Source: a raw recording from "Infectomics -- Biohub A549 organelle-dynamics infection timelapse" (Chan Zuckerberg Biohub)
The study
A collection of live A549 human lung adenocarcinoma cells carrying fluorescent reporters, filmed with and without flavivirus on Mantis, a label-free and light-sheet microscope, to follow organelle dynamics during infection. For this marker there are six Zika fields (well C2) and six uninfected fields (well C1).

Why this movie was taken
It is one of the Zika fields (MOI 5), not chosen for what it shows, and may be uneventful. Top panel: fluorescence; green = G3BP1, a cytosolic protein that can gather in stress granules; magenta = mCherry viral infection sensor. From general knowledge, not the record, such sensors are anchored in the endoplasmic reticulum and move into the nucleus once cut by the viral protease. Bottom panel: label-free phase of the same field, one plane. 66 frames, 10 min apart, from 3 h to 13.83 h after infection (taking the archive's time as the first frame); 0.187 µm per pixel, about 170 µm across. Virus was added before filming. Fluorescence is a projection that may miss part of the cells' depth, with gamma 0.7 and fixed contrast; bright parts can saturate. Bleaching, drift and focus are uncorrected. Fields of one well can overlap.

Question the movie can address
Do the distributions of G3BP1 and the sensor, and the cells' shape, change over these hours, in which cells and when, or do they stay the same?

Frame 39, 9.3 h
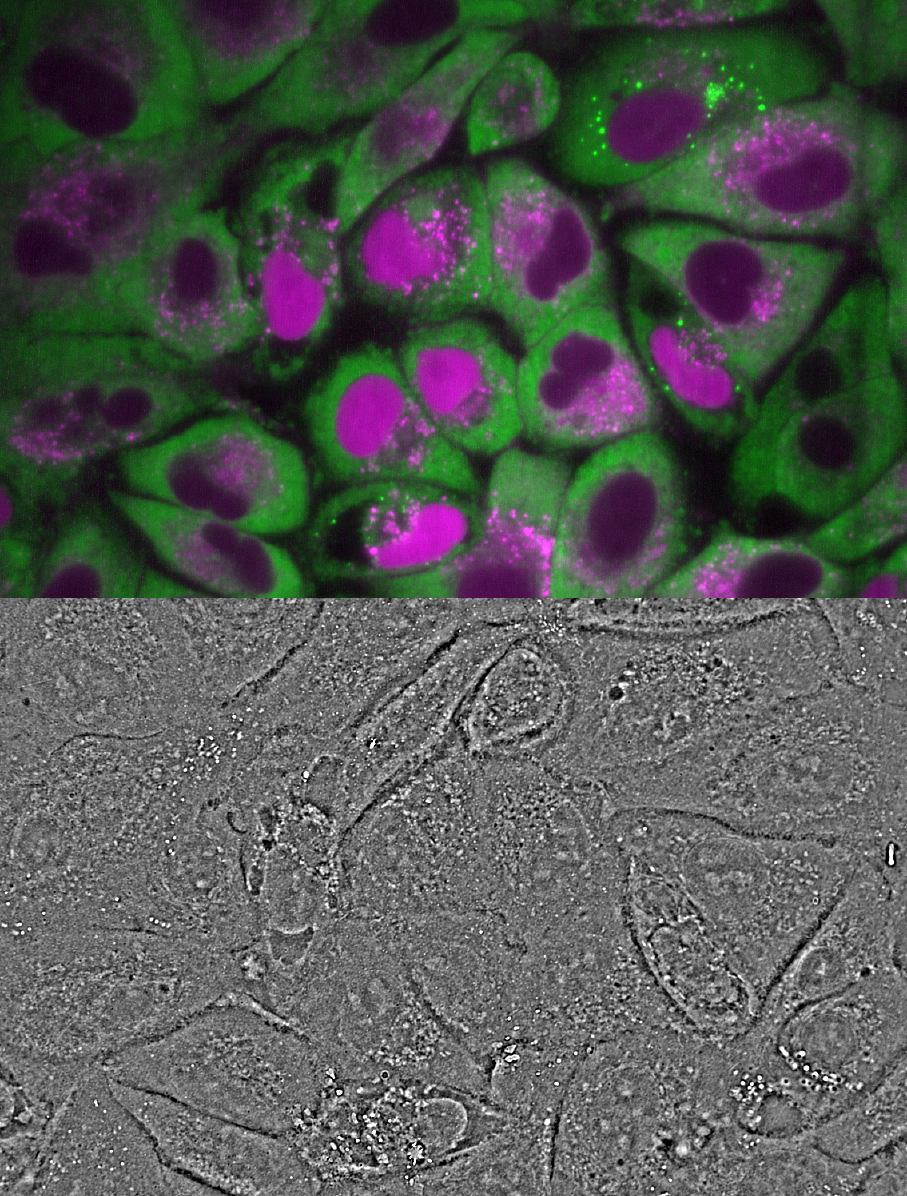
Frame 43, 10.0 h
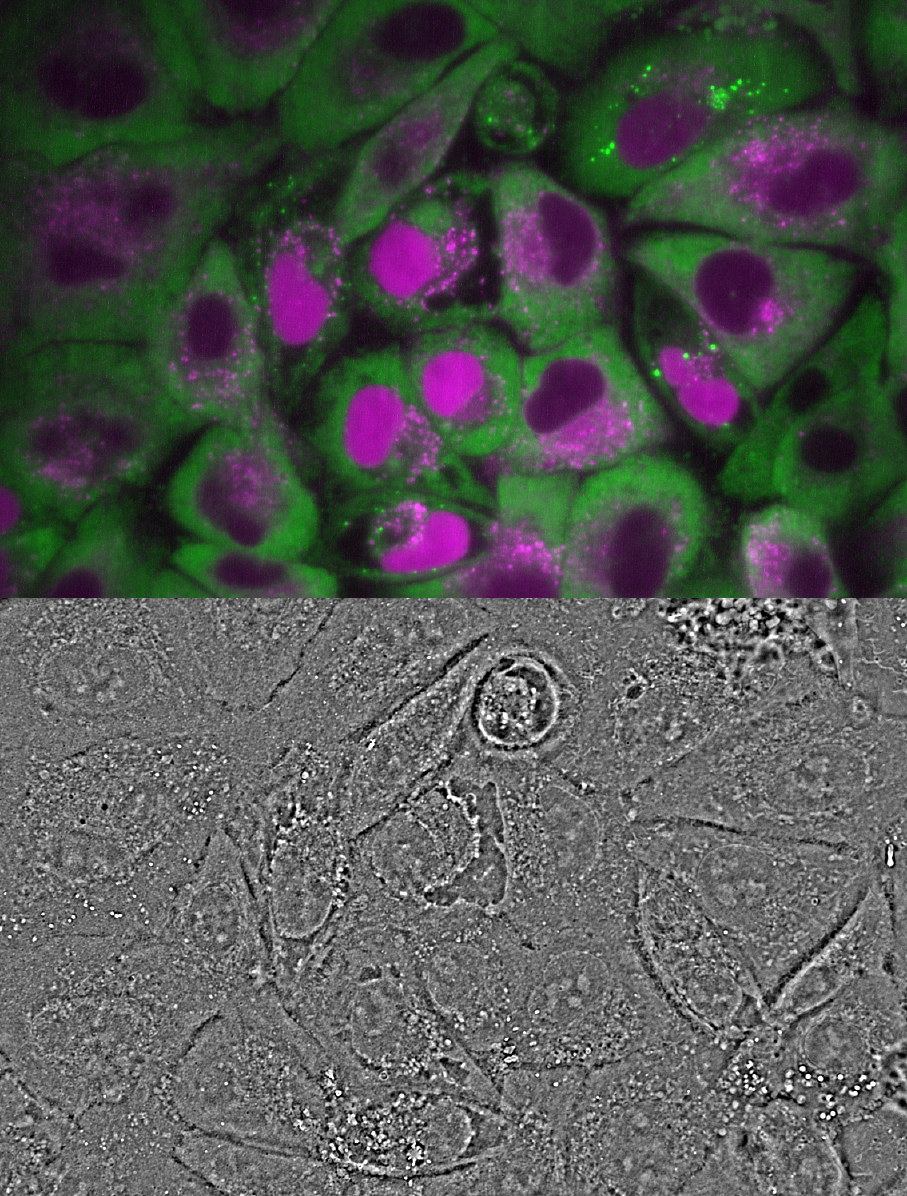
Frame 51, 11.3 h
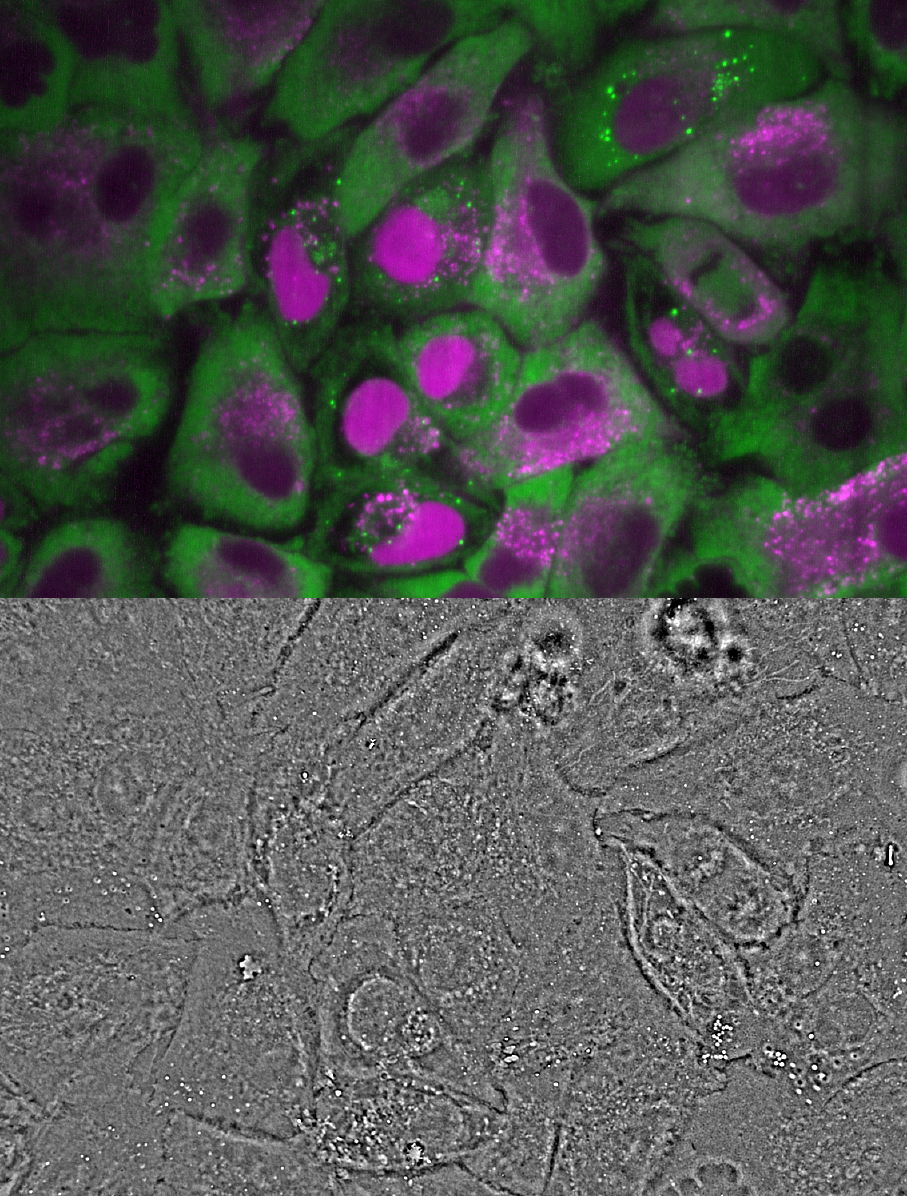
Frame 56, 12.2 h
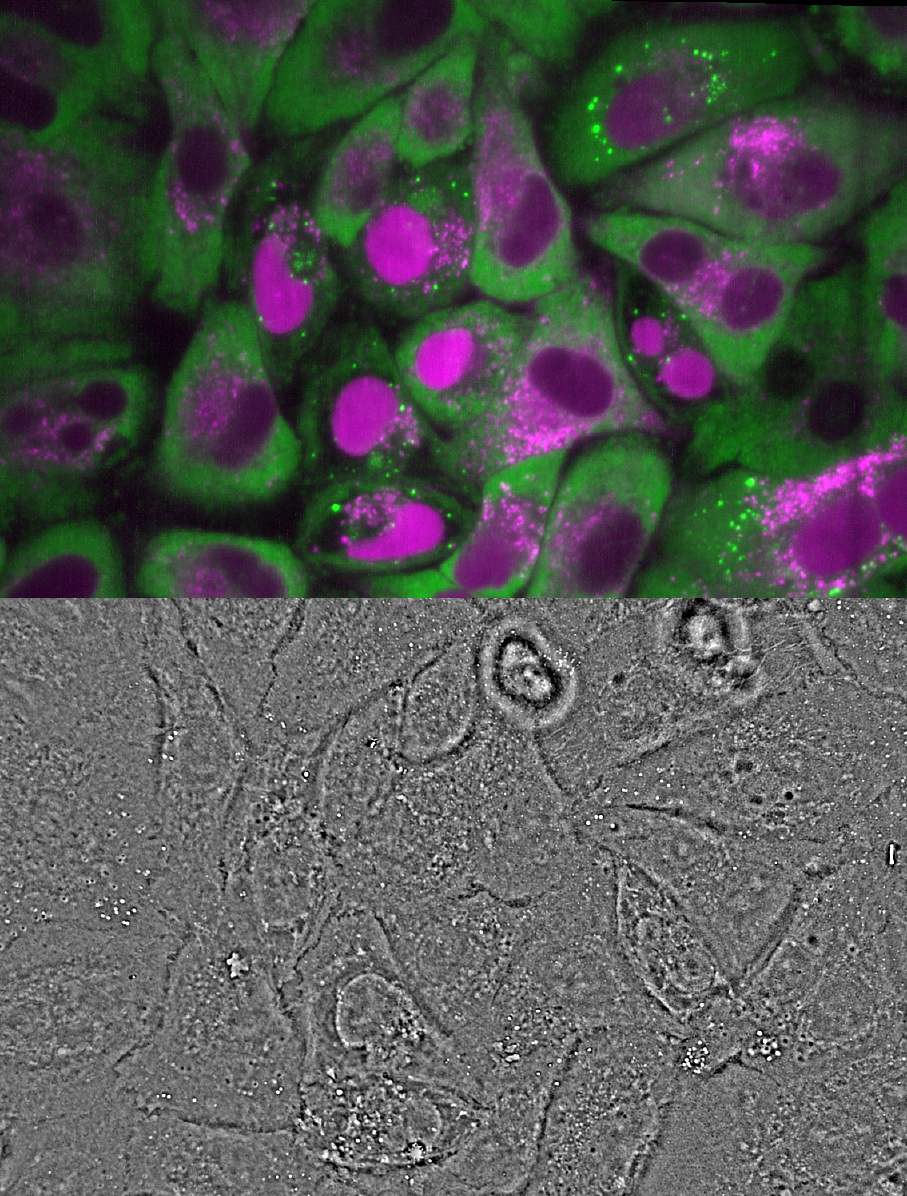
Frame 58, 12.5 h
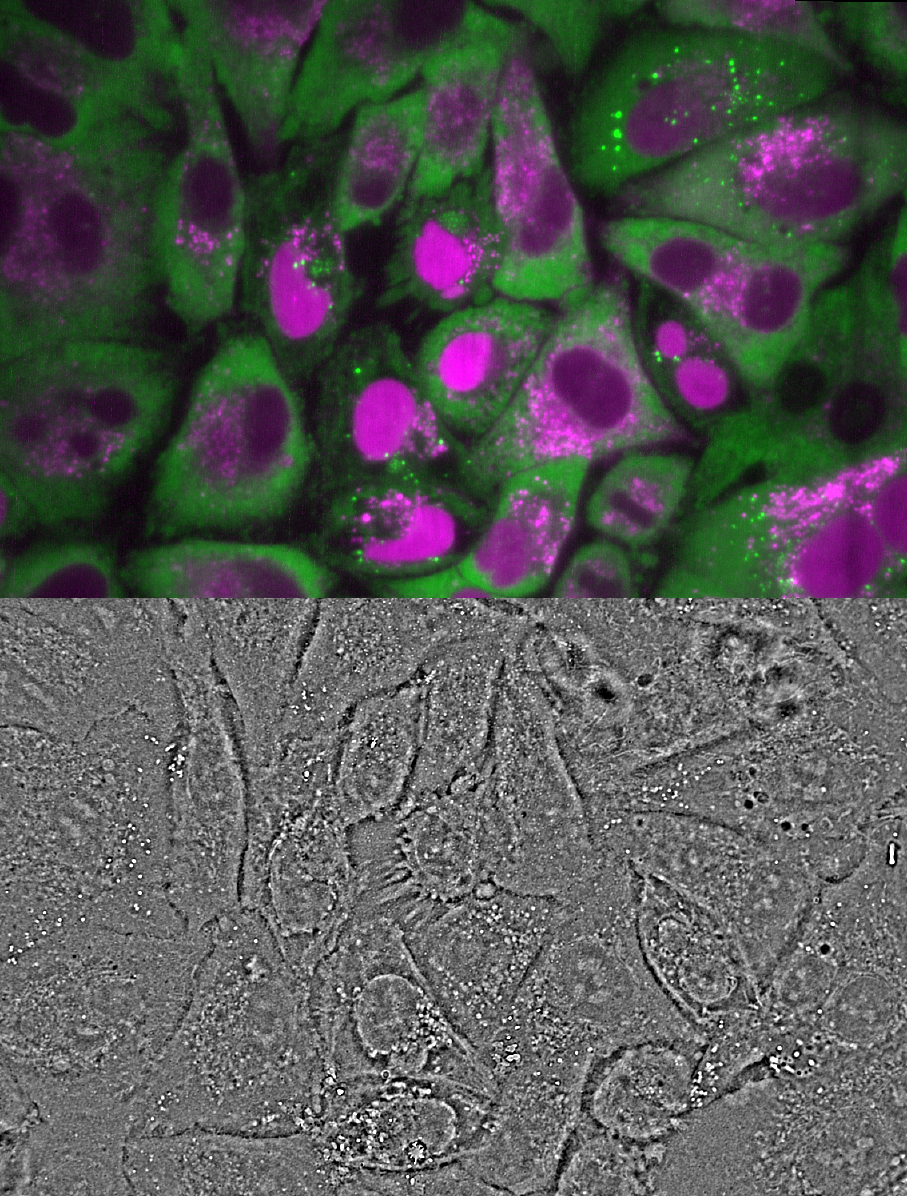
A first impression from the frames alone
An interphase nucleus pinches into what look like two separate mCherry-filled bodies without mitosis, and the cell survives. Seen: one elongated nucleus constricts from about 9.2-9.8 h and by 11.0 h looks like one small and one larger body, maintained to 13.8 h. G3BP1 stays excluded from both, with no mitotic rounding. Both keep similar mCherry, so both are enclosed and probably import-competent or joined by a thin bridge. Puncta and G3BP1 foci sit in the cleft. The constriction follows this cell's loss of cytosolic G3BP1 and its cavities. Inference: perinuclear organelles, virus-remodelled ER or centrosomal microtubules may squeeze a mechanically weakened nucleus. Prolonged survival makes ordinary apoptotic fragmentation less likely.

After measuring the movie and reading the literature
Two-lobed nucleus narrows again in an infected cell
In one Zika-infected cell the shrinking nucleus narrowed into a small and a large lobe without dividing, but the same nucleus already looked two-lobed hours earlier, the lobes may still be joined, and lobed nuclei also occur in uninfected cells.

The tests that would decide this, a z-stack for a bridge, nuclear-envelope and cytoskeletal markers, and a blind count in both wells, could not be run or were not run. What follows rests on one infected cell.

The first reader is right that its nucleus narrows into a small and a large mCherry-filled lobe with no sign of mitosis. The neck falls from 6.7 µm at 8.0 h to about 0 at 12.2-12.8 h, unevenly, as nuclear area falls from about 143 to 100 µm².

Two parts change. First, the lobing is not new. At 4.2-4.8 h, before the reporter enters the nucleus and while G3BP1 fills the cytosol, the nucleus already looks like a small upper and larger lower body with puncta between. It becomes a bean by 5.2 h; the G3BP1 barrier drops from 0.12-0.17 to 0.03. Barriers are low and frames 8-9 blurred, so this shows lobing, not separation. Loss of cytosolic G3BP1 cannot have created the lobes, though it may accompany their tightening.

Second, separation is not steady. Two bodies are segmented in 8 of 16 frames from 11.3 h; the outlines rejoin at 13.7-13.8 h. A thin bridge, a tilting lobe or overlap in the projection could each produce this. The bridge signal may include puncta, so connection is likely but unproven. Equal mCherry says little, since both lobes were filled while joined.

Lobed nuclei are present in uninfected A549 cells. Two measured control nuclei, chosen as lobed, reach barriers of 0.12-0.18; one deepens its cleft and relaxes without dividing. Another bears blebs for hours, and one is briefly notched as a neighbour crosses it. In Zika field 002000 one cell with two mCherry-filled lobes was already lobed before reporter entry. Against this, none of the uninfected nuclei viewed went from bean to apparent separation, and none in the other three Zika fields did either, in eight frames per field.

The best account is a folded nucleus that narrows again as an infected cell deteriorates. Whether infection, shrinkage, organelles or microtubules supply the force is untested. The nearest paper opened describes perinuclear Zika replication compartments (PMC10754076), without nuclear splitting in the passages returned. What remains is a single-cell time course, of low interest unless the z-stack shows true scission or a blind count shows an excess in infected cells.

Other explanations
(a) Virus-remodelled organelles newly squeeze the nucleus, about 18%. For: follows reporter entry and accompanies loss of cytosolic G3BP1 and cavities; an inclusion abuts a lobed nucleus in 002000. Against: lobes at 4.2-4.8 h; lobed uninfected nuclei with puncta in the cleft. No ER, tubulin or dsRNA marker.
(b) True scission, about 12%. For: neck 0-0.1 µm in five consecutive frames. Against: rejoined outlines at 13.7-13.8 h; a bridge below threshold or outside the projected depth would look the same.
(c) Early death-related fragmentation, about 5%. For: area falls and the cell deteriorates. Against: smooth bodies, cell attached for hours.
(d) Two nuclei from the start, touching or overlapping, about 5%. For: two bodies at 4.5 h. Against: continuous bean at 5.2-8 h and simultaneous mCherry filling; overlap in projection not excluded.
Equal mCherry does not discriminate: both lobes were filled while joined.

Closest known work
Nearest opened: PMC10754076 (passages): Zika gathers ER into perinuclear main replication compartments of 50-300 µm², independent of microtubules and actin. Same: perinuclear reorganisation in infected cells. Different: returned passages do not describe nuclear splitting. Left as new: only a time course of one lobed nucleus narrowing in one infected cell.
PMC10766649 (opened, term search): SUN2 links cytoskeleton and nucleus in flavivirus replication; no nuclear shape change in the passages returned.
PMC13517270 (opened, term search): Zika NS3 builds a replication compartment beside the nucleus; no match for deformation, indentation or kidney shape.
PMC13761373 (abstract only): time-lapse NLS-GFP of nuclear blebs that may be long-lived; different: blebs and ruptures, no infection.
PMC516025 (abstract): cytoskeleton affects nuclear lobulation in HL-60 cells. PMC4350100 (abstract): nuclear lobulation after YB-1 loss, arising at mitotic exit.
From memory, not tested: kidney-shaped nuclei around Zika factories and paraptosis-like vacuolation.

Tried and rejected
Automatic dark-nucleus segmentation of early frames leaked into gaps for the focal cell; replaced by a path measure between hand-placed lobe centres, which is insensitive (0.04 for one visibly notched uninfected nucleus). Saturation and mitosis do not explain the shape. Blind counts of lobed nuclei were not done. Phase is one plane and does not resolve a bridge.

